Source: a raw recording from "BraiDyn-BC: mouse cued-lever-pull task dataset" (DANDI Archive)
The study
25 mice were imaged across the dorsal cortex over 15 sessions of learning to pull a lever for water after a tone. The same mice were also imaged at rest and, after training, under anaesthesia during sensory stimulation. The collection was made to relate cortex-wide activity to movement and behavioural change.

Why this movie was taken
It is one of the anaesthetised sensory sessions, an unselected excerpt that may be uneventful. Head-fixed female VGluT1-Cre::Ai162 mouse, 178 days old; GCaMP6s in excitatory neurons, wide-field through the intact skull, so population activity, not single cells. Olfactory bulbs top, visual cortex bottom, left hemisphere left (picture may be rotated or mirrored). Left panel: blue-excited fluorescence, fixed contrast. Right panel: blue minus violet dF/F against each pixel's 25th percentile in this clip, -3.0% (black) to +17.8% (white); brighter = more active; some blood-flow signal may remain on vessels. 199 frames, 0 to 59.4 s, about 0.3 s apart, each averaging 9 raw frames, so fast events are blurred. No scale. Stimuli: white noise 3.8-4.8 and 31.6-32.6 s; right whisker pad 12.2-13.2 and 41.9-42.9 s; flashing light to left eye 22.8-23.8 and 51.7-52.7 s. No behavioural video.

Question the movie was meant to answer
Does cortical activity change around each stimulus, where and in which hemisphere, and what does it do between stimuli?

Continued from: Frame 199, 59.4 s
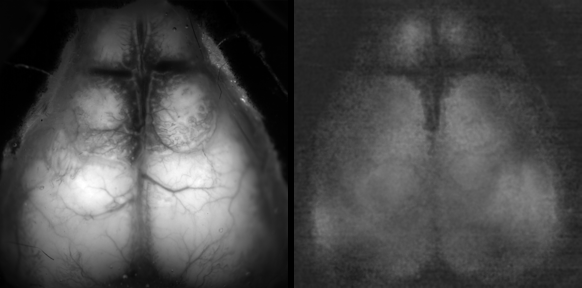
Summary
Excitatory neurons across the dorsal cortex alternate between synchronised active and silent states, as expected under anaesthesia. Recurrent, callosal and thalamic connections probably ignite each active state, and adaptation or inhibition ends it; GCaMP6s decay prolongs the apparent tail. About 14 active states occurred, roughly one every 4 s, all of them bilateral at their peak.

Their routes varied. The first (0 to 2 s) faded from the front, while those at 7.2 to 10.5 s and 28.5 to 31 s began in left visual cortex and shut down from back to front. One began frontolaterally and posteromedially together (3.3 s); others began in frontolateral cortex (17.1 and 49.2 s) or at paired right frontal and right lateral sites (45.0 and 57.0 s). One re-ignited before ending (19.8 to 20.4 s), and another excluded frontolateral cortex (37.5 to 39.6 s).

Compact visual patches fired again after both flashes. The olfactory bulbs, mostly weak at first, became strongly active from about 35 s, peaked near 43.5 s and kept their own timing.

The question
The movie answers this partly. Flash gives the best evidence: right visual cortex rose first both times, 0.3 to 0.5 s after onset (23.1 and 52.2 s), as crossed input predicts, whereas unprompted posterior waves began on the left. The left joined about 0.3 s later, activity spread forward, and visual patches fired a second time at 25.2 s (right) and 54.3 to 54.6 s (both). Left-eye flashes in another session of this mouse, and in two other mice, also favoured right visual cortex within 0.5 s. Whisker stimulation is probable: a wave began within 0.4 s of both stimuli, left lateral cortex led the first and was favoured in both, and the same site was favoured in this mouse's other session. But it was also active spontaneously (8.7 to 9.6 s), and the second wave started posteriorly. Noise produced no identifiable response: one trial fell in a wave that had begun half a second earlier (3.3 s), the other in silence (31.6 to 34.5 s). Between stimuli, cortex kept generating large waves. Two trials per stimulus cannot separate weak responses from these.

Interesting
1. Both olfactory bulbs stayed bright while cortex went silent (41 s), then declined from 54.3 to 58.2 s as cortex re-ignited. Mitral and tufted cells may follow airflow or local circuits. I am fairly confident of the separate timing, but not of its cause. Recording respiration and bulb spiking, with nasal airflow blocked, would test it.

2. Frontolateral cortex stayed silent, with a nearly fixed border, during the wave at 37.5 to 39.3 s, then fired alone on both sides at 39.6 to 40.2 s; a similar late, local rise followed the first flash (26.1 s). Slow recovery from adaptation or local inhibition could gate it out of step. The exclusion is clear, but occurred in one wave. Stimulating this region optogenetically at different delays after a wave, while recording interneurons, would separate these.

3. After each flash ended, visual patches fired again 1.4 to 2 s later, the right first or more strongly, and the same sites were relatively weak in the wave at 58.2 s. Flashes in awake mice also evoke a slow late V1 depolarisation (PMC4537103). Rebound or light-off firing followed by local fatigue would fit. I am fairly confident of the second firing, less so of fatigue. Electrode recordings, varied flash durations, and a shielded right eye would test this.

